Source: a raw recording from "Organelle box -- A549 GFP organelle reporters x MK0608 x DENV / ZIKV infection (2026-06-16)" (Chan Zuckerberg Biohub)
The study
Live human A549 lung adenocarcinoma cells, each well carrying one GFP organelle marker and one mCherry virus reporter, are imaged with or without dengue or Zika virus. They receive MK-0608, an inhibitor of viral genome replication, or its solvent DMSO.

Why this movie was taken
It is one of seven fields from well B4, uninfected and given 30 µM MK-0608, a control for the drug without virus. Related wells are uninfected with DMSO, and Zika-infected with DMSO or MK-0608. Top left: GFP-SEC61B, marking endoplasmic reticulum. Top right: label-free phase, one plane. Bottom left: mCherry pAL17, a Zika translocation sensor; from general knowledge, such sensors are anchored in the endoplasmic reticulum and move into the nucleus once cut by the viral protease. Bottom right: merge, GFP green, mCherry magenta. Spinning-disk confocal, 0.353 µm per pixel. Only four frames, at 0, 6, 12 and 18 h after the first, so cells can move, divide or detach unseen. GFP is a maximum projection that may not span the whole cell depth. Fluorescence is shown with gamma 0.7 and fixed contrast; the brightest parts can saturate. Bleaching, drift and focus are uncorrected. Fields of one well may overlap.

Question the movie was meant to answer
Without virus but with the drug, how do the cells, the endoplasmic reticulum marker and the sensor look over 18 h, and does anything change?

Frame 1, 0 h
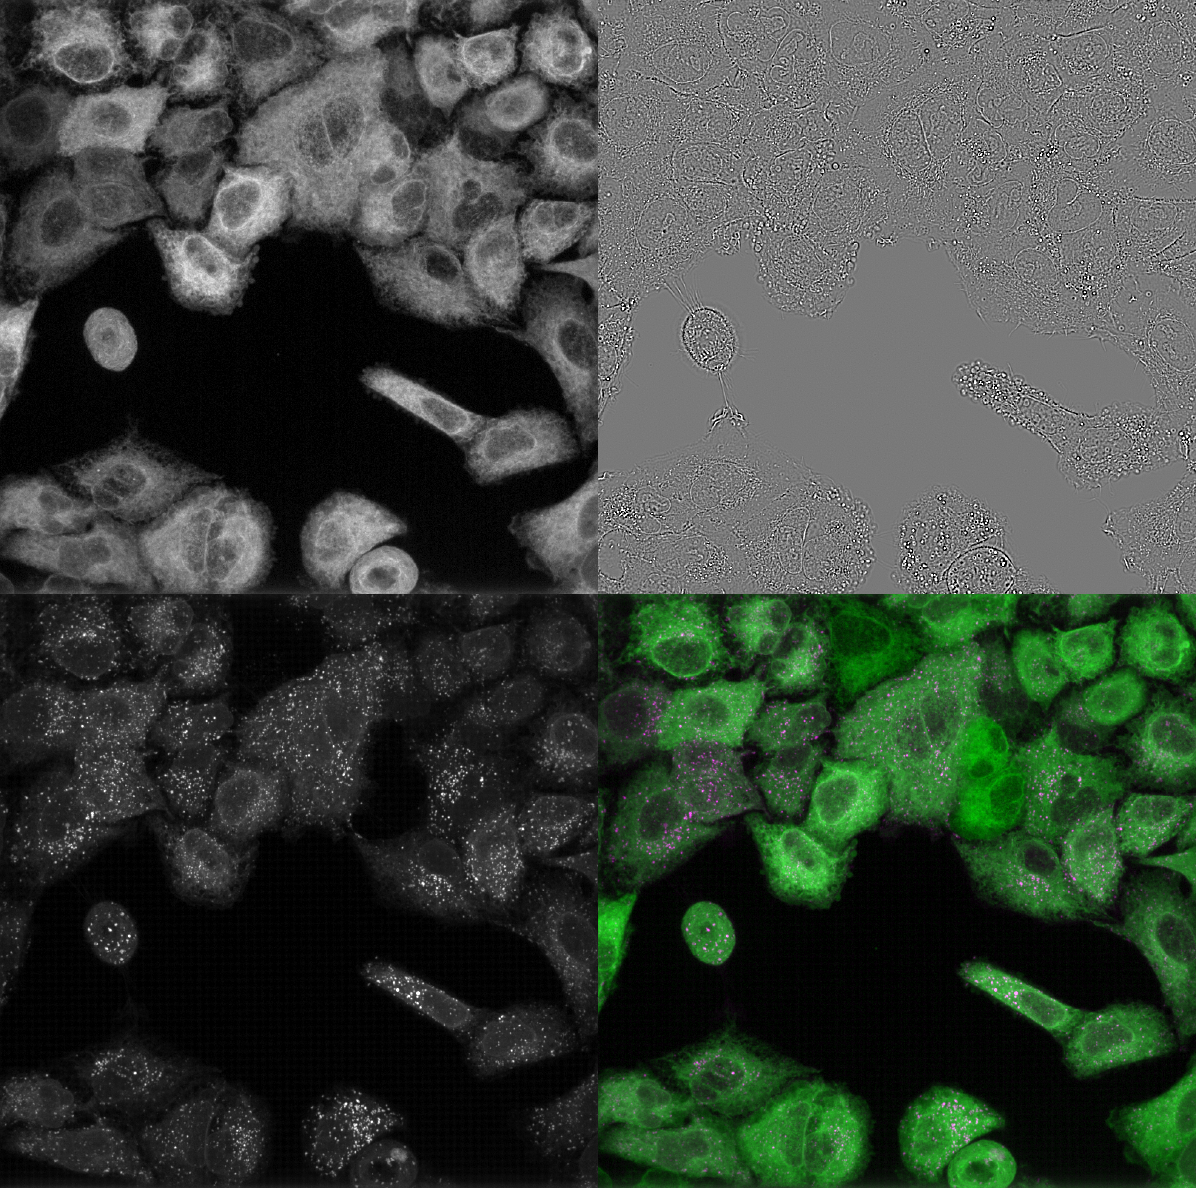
These A549 cells form an epithelial sheet around a cell-free gap of about 22% of the field, and without virus they should keep the Zika sensor intact. SEC61B belongs to the ER translocon, where secretory and membrane proteins enter the ER, so GFP-SEC61B outlines that network and the continuous nuclear envelope. The sensor should stay anchored there unless the viral protease frees its mCherry to enter the nucleus. MK-0608 is a nucleoside analogue whose triphosphate inhibits the viral polymerase (PMC4862633). With no viral target here, any change over 18 h would reflect drug effects, ordinary cell behaviour or imaging, and this well alone cannot separate them.

The ER now looks intact: it fills the cytoplasm, frays into fine strands at spread margins and rings the dimmer nuclei. The sensor gives a weak diffuse signal, faint rims around some nuclei, as expected for an ER-anchored protein, and many cytoplasmic puncta; no nucleus clearly outshines its cytoplasm. The puncta may be lysosomes holding acid-resistant mCherry, or sensor aggregates; no marker here tells which. Expression varies, and a few GFP-positive cells beside the large, apparently binucleate cell carry almost no sensor, so they could not report cleavage. In the gap, one compact cell has rounded up, tethered by thin fibres in phase; it may be entering division or just poorly spread. A second rounded cell, at the lower edge, has an irregular ER-free centre without a clear envelope, perhaps condensed chromosomes, and holds a sensor-bright clump.

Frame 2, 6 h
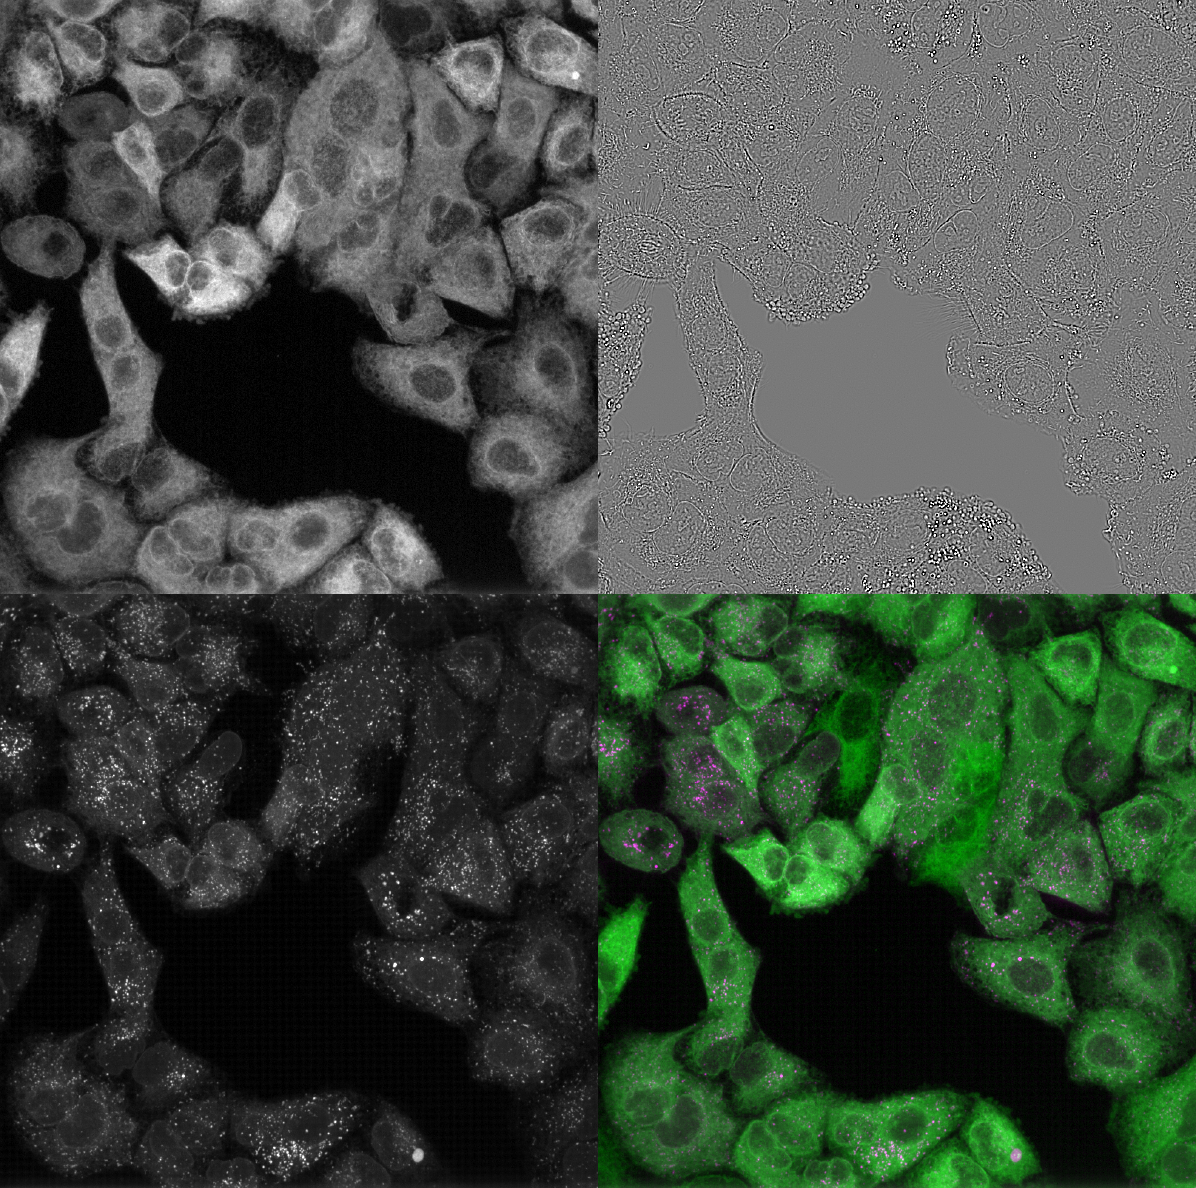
The epithelial sheet has rearranged over six hours as its cells migrate, spread and probably divide, so the drug has not halted ordinary behaviour; the gap has shrunk from about 22% to 14% of the field. A two-nucleus column, either a pair of cells or one binucleate cell, now bridges the gap where the compact cell stood. That cell may have divided and respread, or may be the rounded cell now beside the column's upper end; the long interval hides which. This rounded cell is probably in mitosis: thin retraction fibres surround it in phase, and an irregular patch free of both ER and sensor replaces a rimmed nucleus. A cell at the gap's upper right margin also has a ragged ER-free bar and trailing fibres, so it is probably mitotic too; in other human cells GFP-Sec61β-marked ER is kept out of the spindle zone (PMC10336565). At the upper edge, the strongly GFP-positive cell has probably divided: two small adjacent nuclei now share its bright ER label. Along the lower edge, cells have spread into a more continuous border.

Elsewhere the ER still fills the cytoplasm and rings the nuclei, without obvious collapse or vacuolation. The sensor remains punctate with faint nuclear rims, supporting ER anchoring; no nucleus outshines its cytoplasm. One large sensor-bright body in a lower-edge cell may be an aggregate, an engulfed fragment or debris; it lies close to where the rounded cell held a sensor-bright clump at 0 h, so it may be the same material.

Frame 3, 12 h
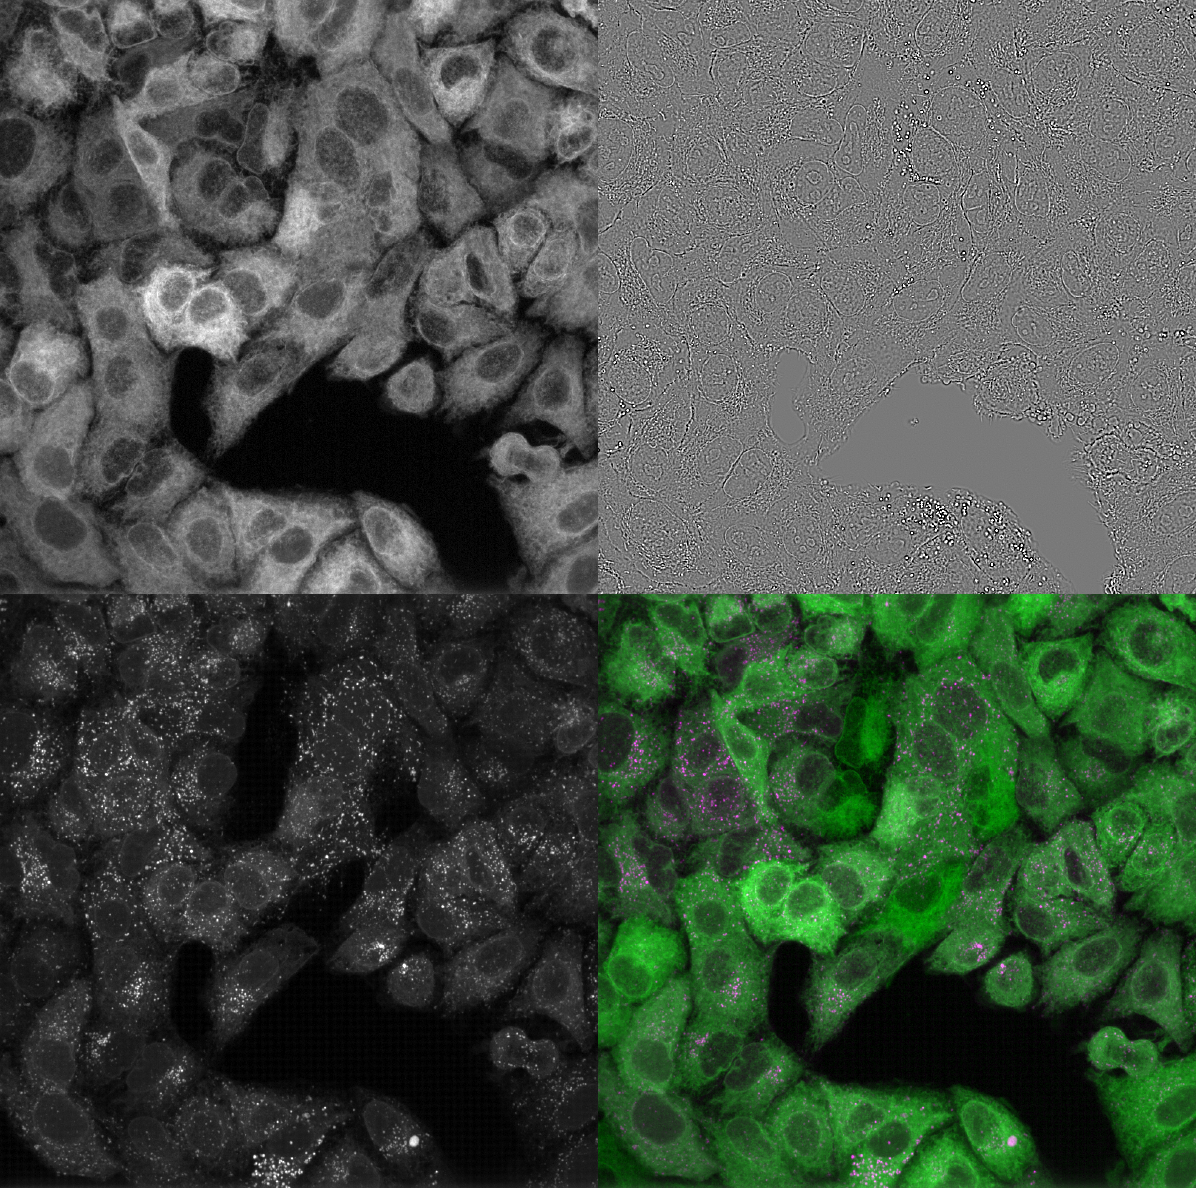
The sheet is closing its gap, now about 6% of the field, by migration, spreading and probably division, so 30 µM MK-0608 has not stopped these behaviours. Cells have filled the space beside the two-nucleus column, and an elongated cell reaches almost to the lower border, leaving a narrow slit. Behind it, a GFP-positive cell with almost no sensor has moved into the gap. It probably came from the sensor-poor patch beside the large binucleate cell, but part of that patch is still there, so two neighbours have separated or one cell has divided. The two small nuclei in the brightest ER cell have enlarged, supporting recent division there. At the gap's right margin, a compact two-lobed cell is probably finishing cytokinesis, although its chromosomes are unlabelled. Where one sensor-poor nucleus lay to the left of the binucleate cell, there are now two, perhaps daughters.

The ER still fills spread cells and rings their nuclei. Sensor puncta cluster beside some nuclei, but no nucleus clearly gains mCherry, so cleavage is not evident. The large sensor-bright body stays with its lower-edge cell, making loose debris less likely.

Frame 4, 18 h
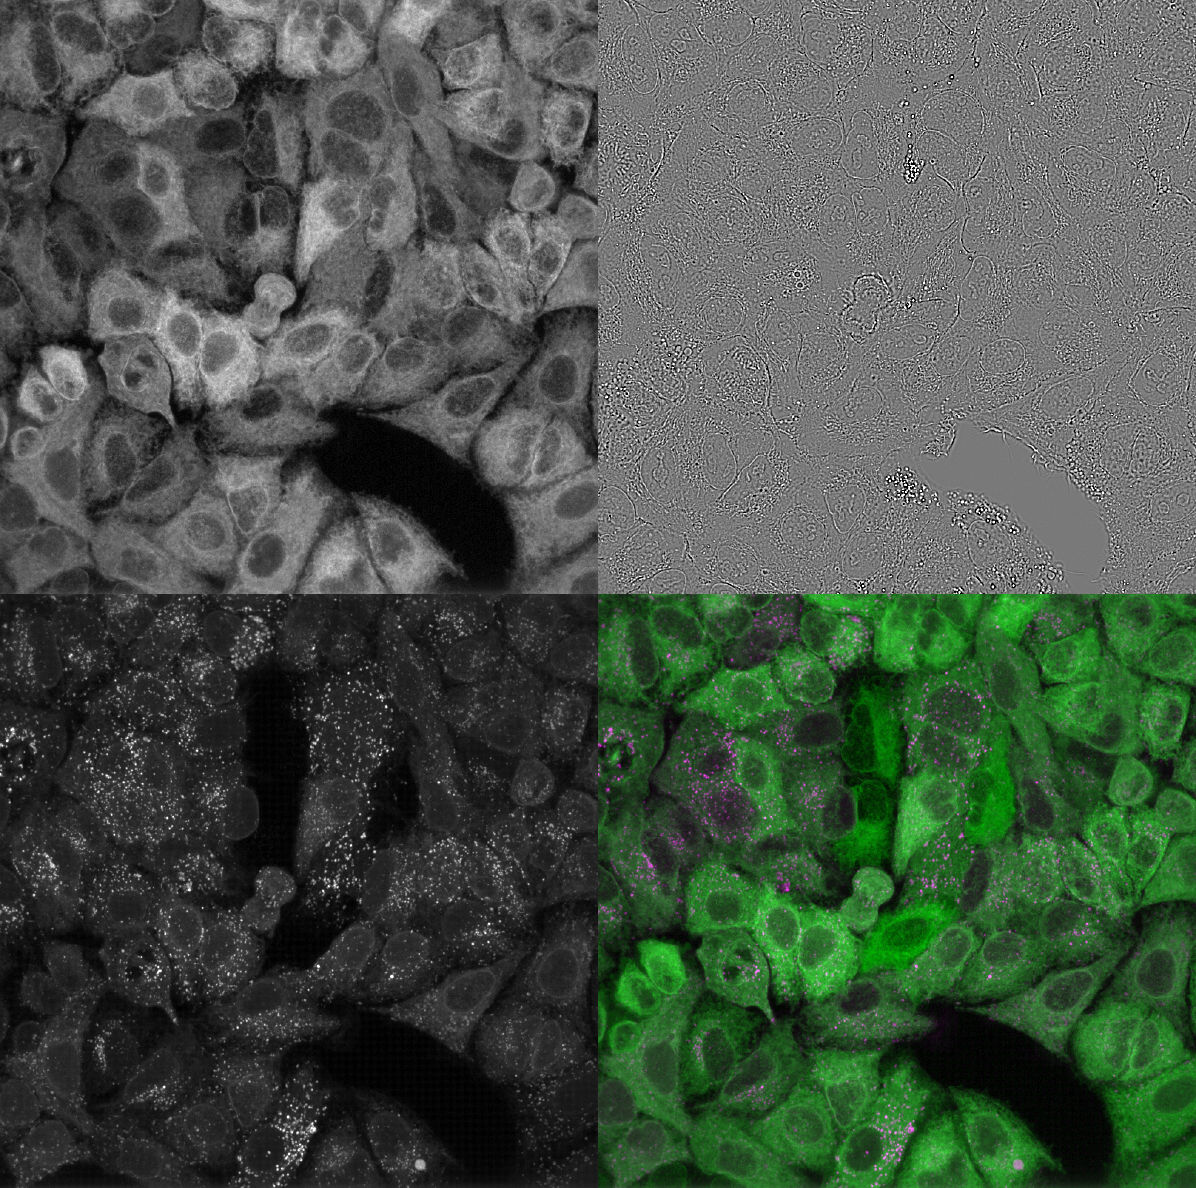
Cells keep closing the gap and probably dividing, so 18 h of MK-0608 has prevented neither. The narrow slit has closed, and the remaining gap is about 2.5% of the field as cells spread from its margins. The two-lobed cell at the right margin has given way to a broad pair of adjacent nuclei, supporting the earlier reading of cytokinesis. A new two-lobed cell beside the bright ER pair is probably dividing, and a GFP-bright, weakly sensor-labelled cell at the left edge now appears as two compact bodies, perhaps daughters. The bright ER pair has spread further, with larger nuclei.

The ER still fills most cells and rings their nuclei, and its typical brightness within cells matches 0 h. Two cells, at the left edge and below the bright pair, show irregular areas free of ER and sensor. Similar cells were present at 6 h, and uninfected DMSO cells show them too, so these are more probably mitotic cells with condensed chromosomes than drug-induced vacuoles. The sensor remains punctate, and its brighter diffuse signal in the two-lobed cell probably reflects rounding. Its typical signal within cells is about 15% above 0 h, a modest rise that may come from expression or crowding. No interphase nucleus clearly gains mCherry, consistent with uncleaved sensor.

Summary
A549 cells form an epithelial sheet whose ER network, outlined by GFP-SEC61B, fills the cytoplasm and continues into the nuclear envelope. The Zika sensor should stay ER-anchored unless viral protease cuts it, and MK-0608 has no viral polymerase to block here. At 0 h the cells surrounded a gap of about 22% of the field, and sensor puncta dotted the cytoplasm of most of them. By 6 h the gap was 14%, a two-nucleus column bridged it, the brightest ER cell had probably divided, and two cells with ER-free centres and fibres in phase were probably in mitosis. By 12 h the gap was 6%, and a two-lobed cell was probably finishing cytokinesis at its right margin. By 18 h a broad pair of nuclei had replaced it, another two-lobed cell had appeared, and about 2.5% of the field was still open. Migration, spreading and probably division all contributed, but six-hour intervals hide their shares. The ER stayed reticular in interphase cells, and no interphase nucleus clearly gained mCherry.

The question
Largely answered for gross changes. Without virus but with 30 µM MK-0608, cells stay attached, close their gap and probably divide. The ER fills the cytoplasm and rings nuclei in all four frames, at steady brightness and without widespread collapse or vacuolation. The sensor remains punctate and weakly diffuse, with faint nuclear rims from 0 h; nuclei that could be measured were typically about 0.7 times as bright as their surroundings and never brighter. The main change is crowding. Sensor signal within cells rises about 15%, but two uninfected DMSO fields rise by about 30–40%, so the drug is not needed for this. Those fields lost 14–17% of field area from their gaps by 12 h, against 16% here, so no gross slowing shows, and they also contain cells with ER-free centres like those here, probably mitotic. In one Zika-infected DMSO field mCherry fills many nuclei by 12 h, so the readout can detect cleavage; in one infected field with the drug fewer nuclei fill by 18 h. With so few fields and one well each, mild slowing or ER stress is not excluded.

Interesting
1. Sensor puncta persist in cells whose SEC61B forms no matching puncta: at puncta the sensor is nearly four times its surroundings, and SEC61B only a few percent higher. In the infected DMSO field, puncta also remain in cells whose nuclei have filled, so this pool seems out of reach of cleavage and nuclear import. They may be lysosomes, where mCherry is known to stay fluorescent (PMC3931630), or aggregates. That they are not simply ER is fairly sure; their identity is not. Co-label with LAMP1, and test whether blocking lysosomal proteolysis or autophagy changes them.

2. Sensor-poor cells beside the large binucleate cell stay sensor-poor at every time point, including through a probable division by 12 h. This could mean heritable loss or silencing of the reporter, leaving cells that would be scored falsely as uninfected. Persistence is fairly sure; lineage is not. Track at shorter intervals, then sort these cells and measure reporter DNA and RNA.

3. The large cell appears to keep two nuclei from 0 to 18 h without dividing, while neighbours probably divide. It may have failed cytokinesis and arrested, or simply cycle slowly. Confidence is moderate. Label membranes, DNA and a cell-cycle reporter, and compare binucleate frequency with DMSO, since this cell was already binucleate at the first frame.

